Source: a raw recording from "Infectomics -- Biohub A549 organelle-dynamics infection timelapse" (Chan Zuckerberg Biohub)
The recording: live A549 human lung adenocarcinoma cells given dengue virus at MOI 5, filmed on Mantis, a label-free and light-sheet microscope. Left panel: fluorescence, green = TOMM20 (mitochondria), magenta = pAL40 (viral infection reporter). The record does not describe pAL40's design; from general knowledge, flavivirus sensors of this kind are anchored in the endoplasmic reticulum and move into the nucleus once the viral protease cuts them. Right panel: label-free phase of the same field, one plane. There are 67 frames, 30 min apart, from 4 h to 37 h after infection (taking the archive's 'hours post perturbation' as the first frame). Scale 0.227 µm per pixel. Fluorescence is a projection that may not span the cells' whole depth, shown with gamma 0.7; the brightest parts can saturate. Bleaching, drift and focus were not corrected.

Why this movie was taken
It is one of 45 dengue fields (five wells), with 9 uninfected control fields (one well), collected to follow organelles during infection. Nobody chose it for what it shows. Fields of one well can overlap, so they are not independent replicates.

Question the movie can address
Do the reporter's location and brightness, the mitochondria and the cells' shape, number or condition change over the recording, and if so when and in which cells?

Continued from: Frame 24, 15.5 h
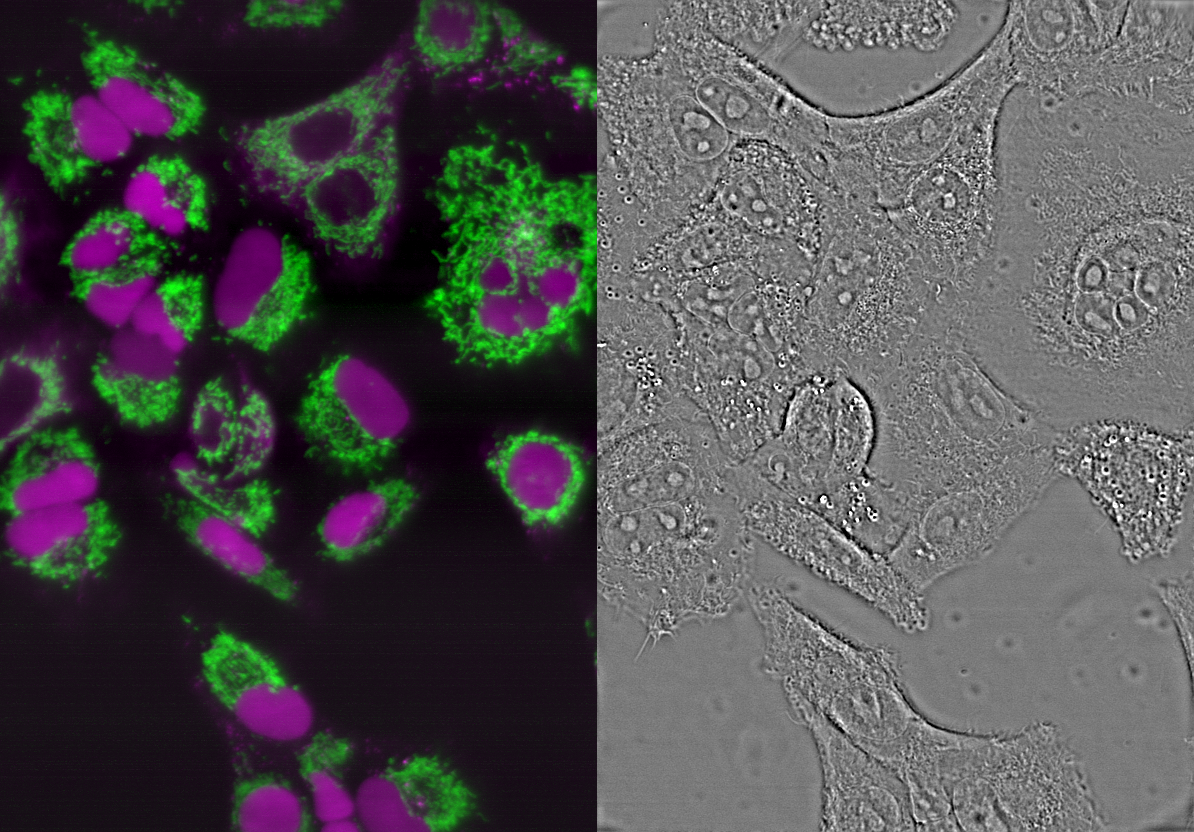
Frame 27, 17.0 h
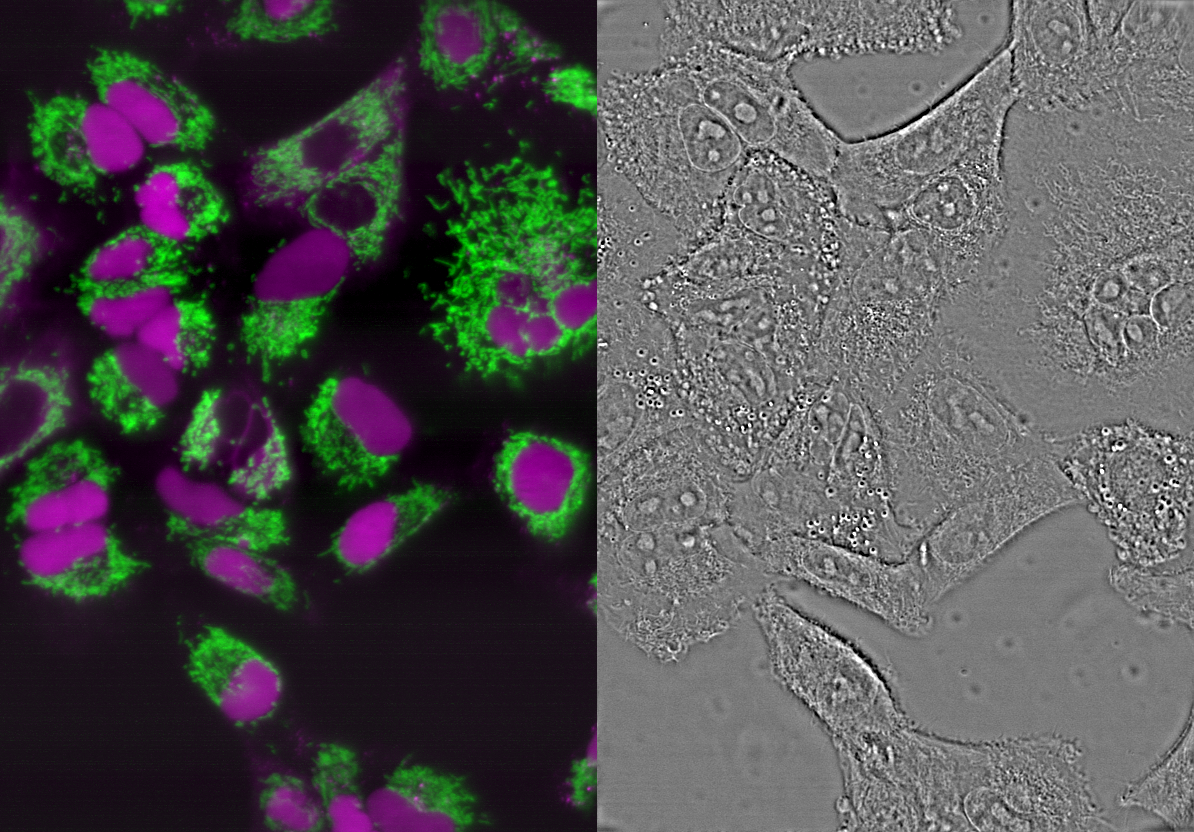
The dim cell's daughters strengthen the case that mitosis alone does not load pAL40 into nuclei. Both had flattened by 16 h, and at 17 h their facing nuclei are still dim inside, with reporter along the borders and TOMM20 in outer crescents. Daughters of bright cells had refilled well before this stage, as an inherited cleaved pool would allow. Their bright former partner remains positive.

At the lower margin, a third reporter-positive cell has probably divided: it was a sphere with faded nuclear pAL40 at 16.5 h, and by 17 h at least one small nucleus nearby holds reporter again. The field edge hides the full outcome.

Several of the giant cell's lobes now hold more pAL40, supporting slow, late cleavage, although mitochondria shifting off them could add to this. The compact droplet-filled cell's nucleus stays evenly filled, so its rise was lasting. The upper-right pair remains dim. The knobbly upper-margin cell has spread into view with reporter in its nucleus, arguing against imminent death.

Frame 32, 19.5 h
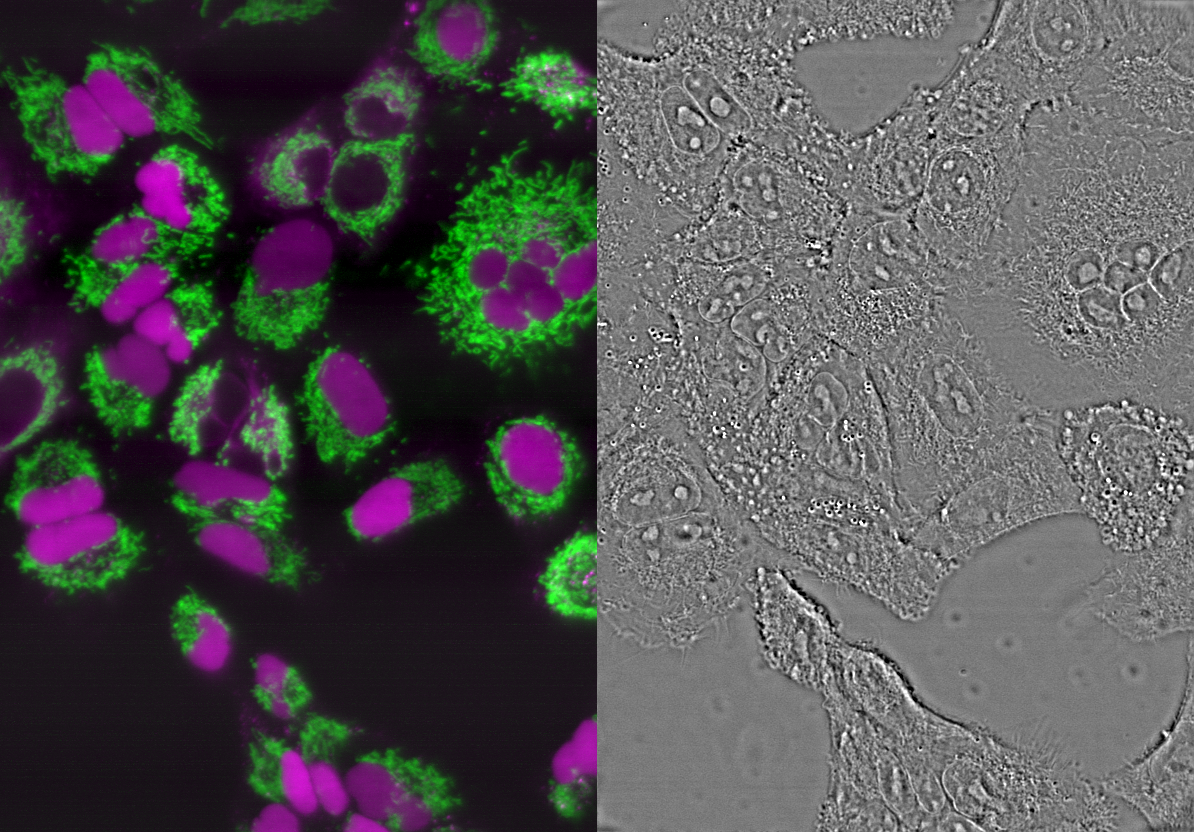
Two mitoses within an hour of each other repeat the inherited-pool comparison. The isolated reporter-positive cell below the cluster, the fourth such divider, was flat at 17.5 h and a sphere with faded nuclear pAL40 at 18 h. By 18.5 h it had two small daughters whose nuclei already held reporter. One of the dim upper-right cells was a sphere at 18.5 h and two daughters by 19 h. At 19.5 h their nuclei remain weak, the inner one slightly fuller, perhaps from early cleavage or overlying cytoplasm. Its neighbour did not divide and stays dim, so these are two cells. The dim daughters born at 15.5 h still show bordered, unfilled nuclei, probably uninfected or with too little protease.

The giant cell's lobes now fill more evenly, supporting slow cleavage throughout its shared cytoplasm; their mitochondria stay long at the periphery. Reporter-positive cells elsewhere remain spread with dense mitochondria, so some 12 h of nuclear reporter has not brought obvious mitochondrial collapse or death.

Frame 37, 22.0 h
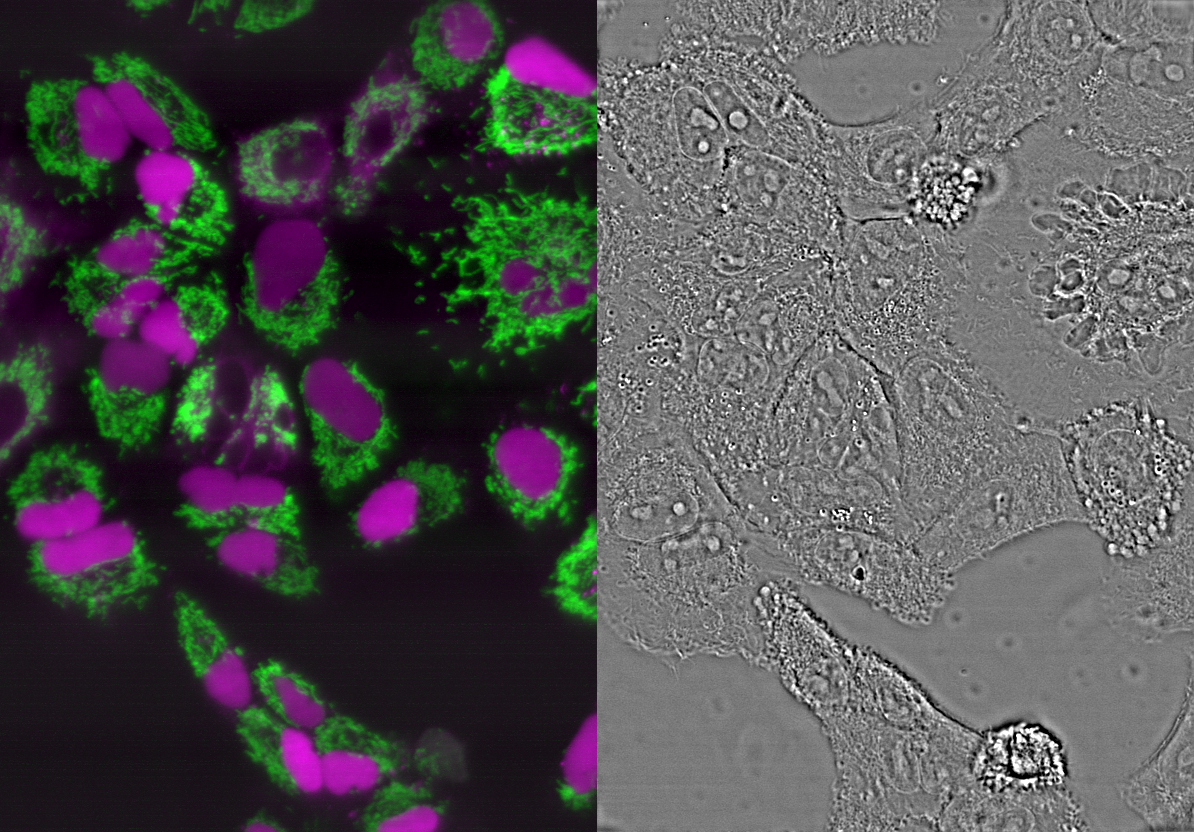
Cell death has begun, but it does not yet track with viral protease activity. At the lower cluster, a cell with moderately filled nuclear pAL40 was flat at 19.5 h. By 20 h it was a heavily blebbing ball with scattered TOMM20 and no bright nucleus. A dim cell beside the upper-right daughters, probably the undivided neighbour, collapsed similarly between 20.5 and 21 h. Neither recovered, and both persist as refractile remnants. Such rapid blebbing suggests apoptosis, in which caspases activate actomyosin contraction, although lytic death remains possible. The lost signal may reflect leakage or proteolysis, or a tall corpse leaving the imaged depth. The second death could be unrelated to infection, or follow an infection the reporter missed.

The giant cell is filling with large vacuole-like compartments. From 21.5 h a row of pale, rounded chambers opens around its granular centre, enlarging by 22 h. TOMM20-labelled threads lie both between the chambers and beyond them, so they probably sit inside the spread cytoplasm rather than being lobes of a retracting edge, though retraction leaving mitochondria behind is possible. Swollen ER or endosomes could form such chambers. Its nuclear lobes look dimmer and partly obscured. Most brightly positive cells remain attached with dense mitochondria.

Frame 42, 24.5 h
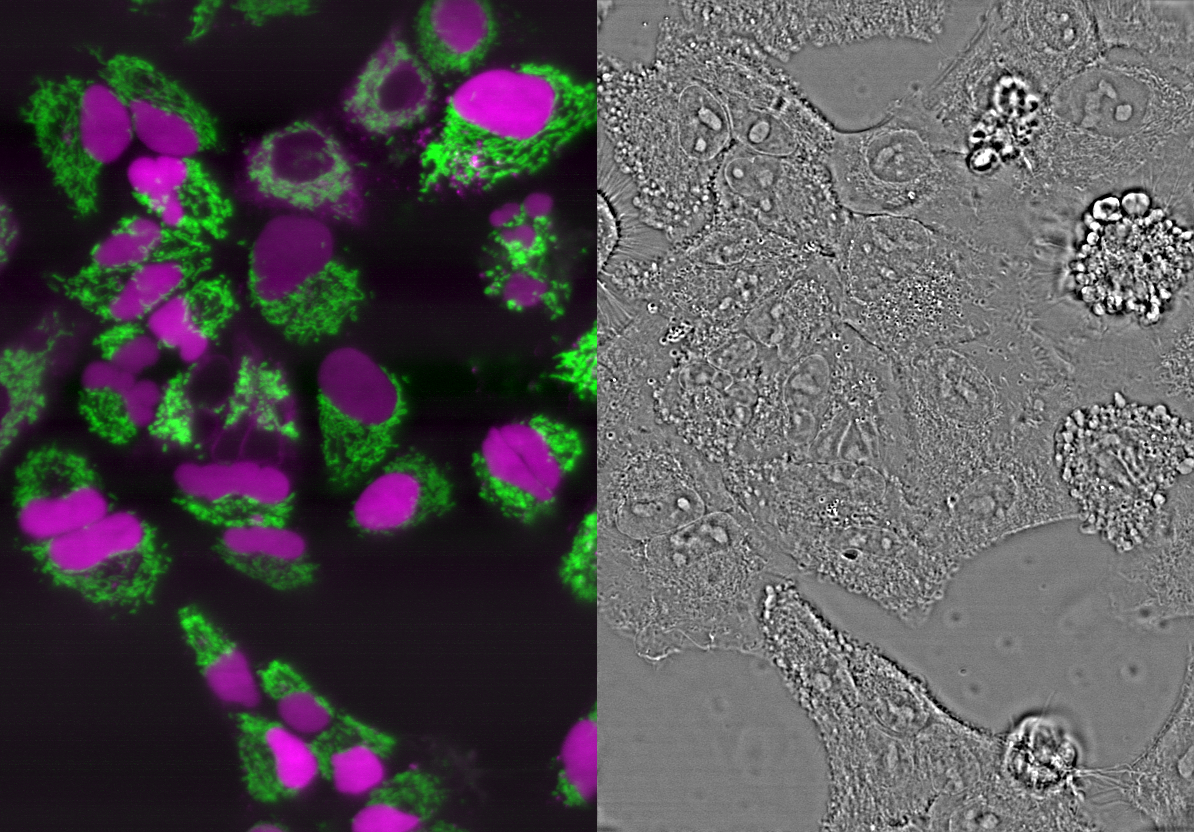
The giant cell probably dies here, after about three hours of vacuolation. Its chambers had packed into a foam by 22.5 to 23.5 h, thinned to one side by 24 h, and its nuclear lobes again clearly held pAL40. By 24.5 h it was a blebbing ball with clumped TOMM20 and shrunken, separated pAL40 bodies. The abrupt contraction resembles apoptosis, but vacuolation first leaves a paraptosis-like death possible, and mitotic catastrophe in a multinucleate cell could look similar. Its modest pAL40 means the brightest reporter still does not predict death.

Two more reporter-positive cells divided, the fifth and sixth: one in the crowded left cluster, one droplet-laden at its right edge. Both were spheres at 23 h with nuclear pAL40 lost, and had small positive nuclei by 23.5 h, again fitting an inherited cleaved pool. The left-cluster cell is probably the outer daughter of the first mitosis, dividing again some 17 h after its birth although its nucleus had filled in between. The droplet-laden cell's two daughter nuclei were separate at 23.5 h but press flat against each other by 24.5 h, so its daughters are either tightly apposed or rejoined after failed cytokinesis. A further cell, mostly outside the field at the left, rounds on retraction fibres at 24.5 h, its outcome hidden.

One very bright cluster nucleus, already lobed at 19.5 h and rounder since, is lobed again at 24 h, probably through squeezing. The upper-right daughters and the dim pair remain unfilled.

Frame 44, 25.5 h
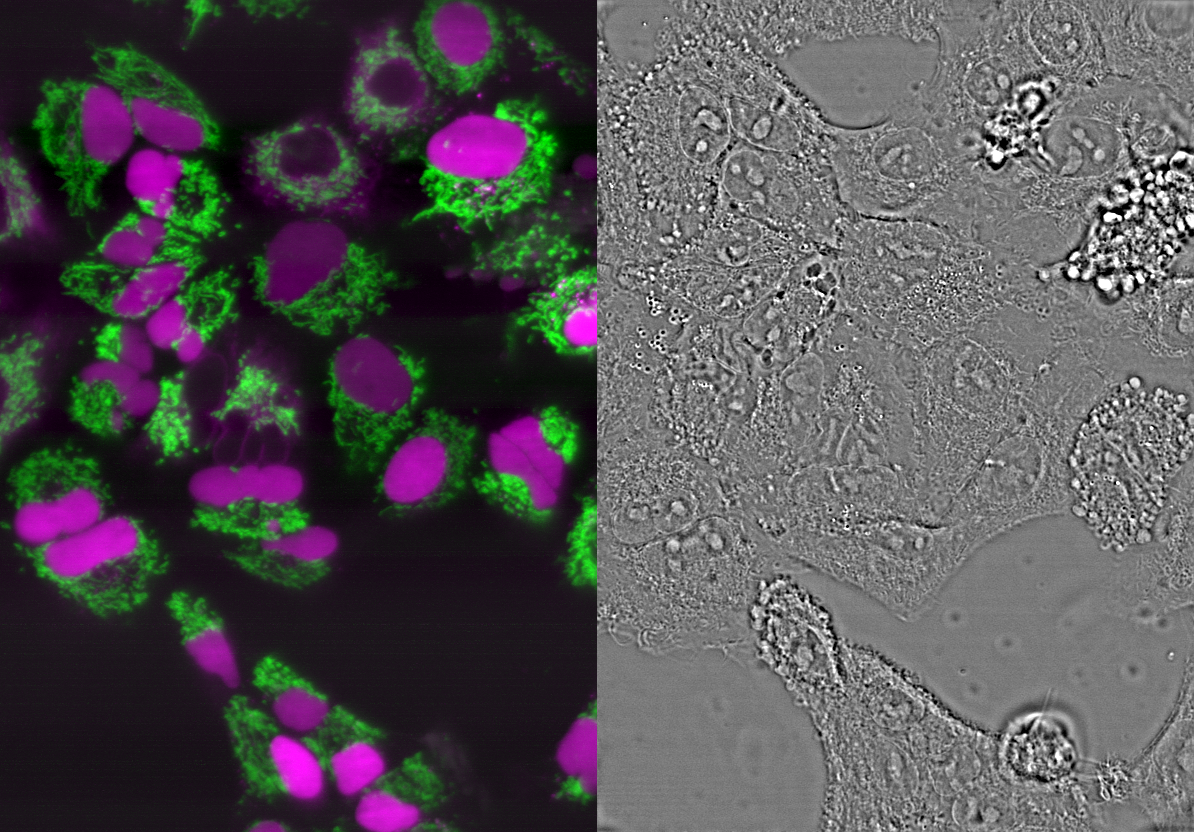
The giant cell does not recover: its contents go on breaking up, supporting death over a temporary contraction. By 25 h its pAL40 bodies have dimmed and moved to the edges, leaving short, scattered mitochondria. At 25.5 h the blebbing mass has been drawn into a tapered shape without regaining a flat margin, perhaps tugged by remaining adhesions or by a bright reporter-positive cell that has moved in beside it. The retained TOMM20 shows only that mitochondrial outer membranes persist, not that they work.

The droplet-laden cell that divided at 23 h has not separated into two spread daughters. Its two filled nuclei stay pressed together along a straight border inside one knobbly outline, with mitochondria gathered into a cap beyond each. Either the sisters remain closely apposed or cytokinesis failed and left a binucleate cell. The cell at the upper tip of the lower cluster shortens into a refractile oval, which may be early loss of adhesion. It keeps nuclear pAL40, so it has not opened its nuclear envelope for mitosis, and it is not clearly dying.

The lobed cluster nucleus has largely rounded again, favouring squeezing over damage. The dim upper-right daughters remain unfilled.

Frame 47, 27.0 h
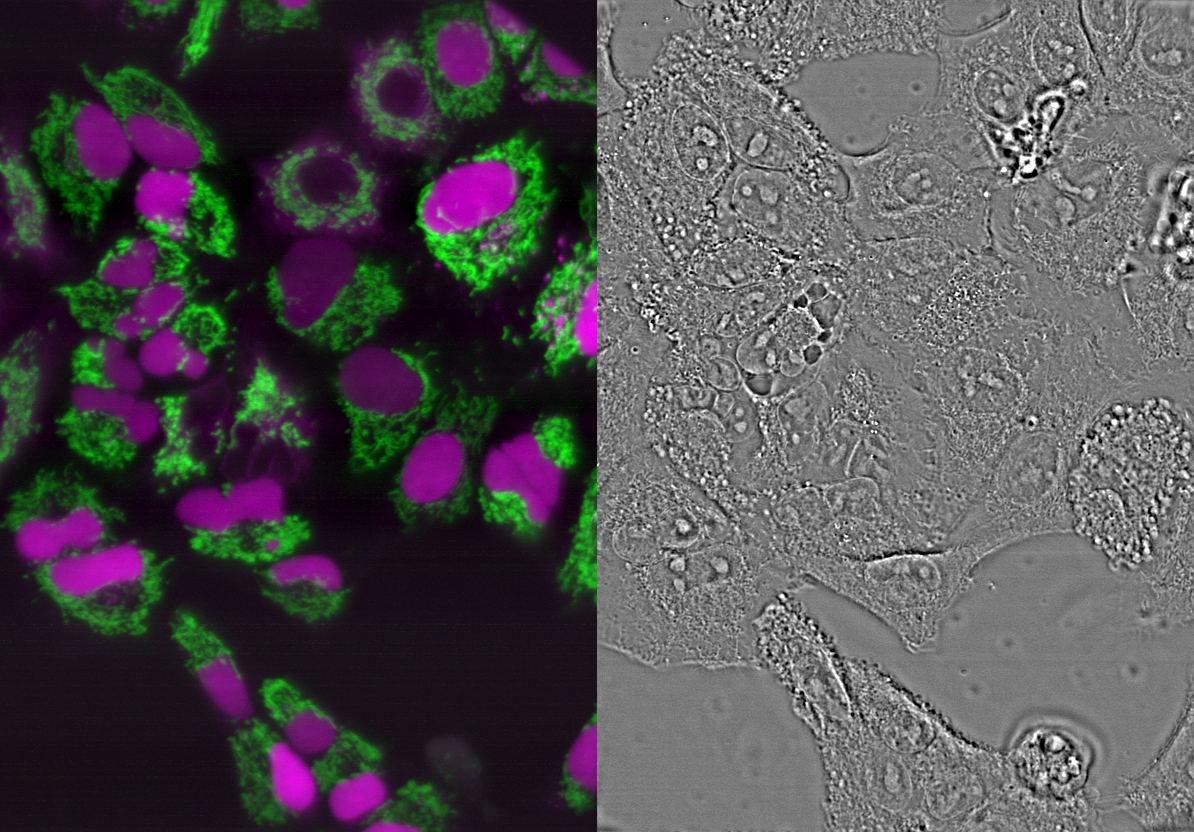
The giant cell's corpse has lost most of its hold and probably been pulled aside. By 26 h it lay largely beyond the field edge, trailing a long beaded strand that had shortened to a stub by 26.5 h. This supports remaining adhesions as the cause of its earlier taper. Its scattered TOMM20 left with it, and neighbours now occupy much of the space.

The brightest reporter-positive cell nearby spreads its mitochondria more evenly around its filled nucleus. The tip cell and the droplet-laden cell with two apposed nuclei also keep nuclear pAL40 and dense mitochondria, and neither has progressed to collapse. In the two cells nearer the giant cell that filled early, nuclear pAL40 has fallen to about 60% of its earlier peak while other nuclei stay bright. The reporter in them is probably being lost faster than new cut pAL40 arrives, with bleaching perhaps adding to the fall.

Within the left cluster, a reporter-positive cell gains a sharp outline with angular spaces, enlarging from 26 h. It is probably pulling away from its neighbours, though vacuoles could look similar. The dim upper-right daughters still show unfilled nuclei ringed by mitochondria, and no cell visibly divides.

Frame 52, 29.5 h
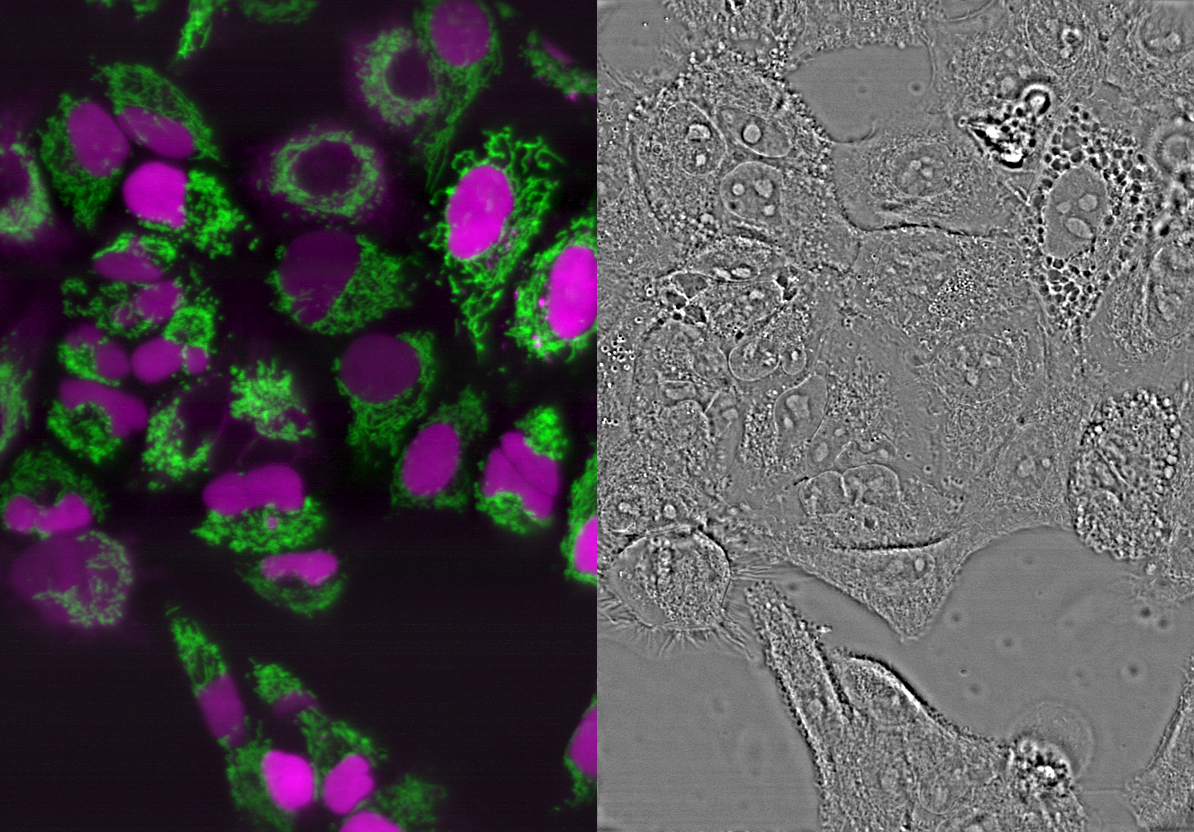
A strongly reporter-positive cell is filling with vacuole-like bodies, much as the giant cell did in the hours before it died. They appear faintly at 28.5 h, are obvious by 29 h and crowd around the nucleus by 29.5 h. Over the same period its mitochondria separate into long threads, probably pushed into the spaces between, though fusion could also lengthen them. Swollen ER or endosomes would explain this, and ER-derived vacuoles that end in paraptosis-like death have been described in Zika-infected cells (PMC6971992); lipid droplets remain possible. Its nucleus still holds pAL40, so it is not yet dead.

A seventh reporter-positive cell, in the lower-left pair, probably entered mitosis. Flat at 29 h, by 29.5 h it is a sphere on retraction fibres, with scattered mitochondria and pAL40 dispersed from its nucleus. Its partner did not round, so the pair was two cells.

The two early-filled cells nearer the giant cell's former place continue to lose nuclear pAL40, now about half their peak. At the lower cluster, a round corpse collapses by 27.5 h beside a translucent bubble, probably late membrane rupture. In the left cluster, the angular spaces close around one cell while similar ones open beside its neighbour, favouring intercellular gaps over vacuoles.

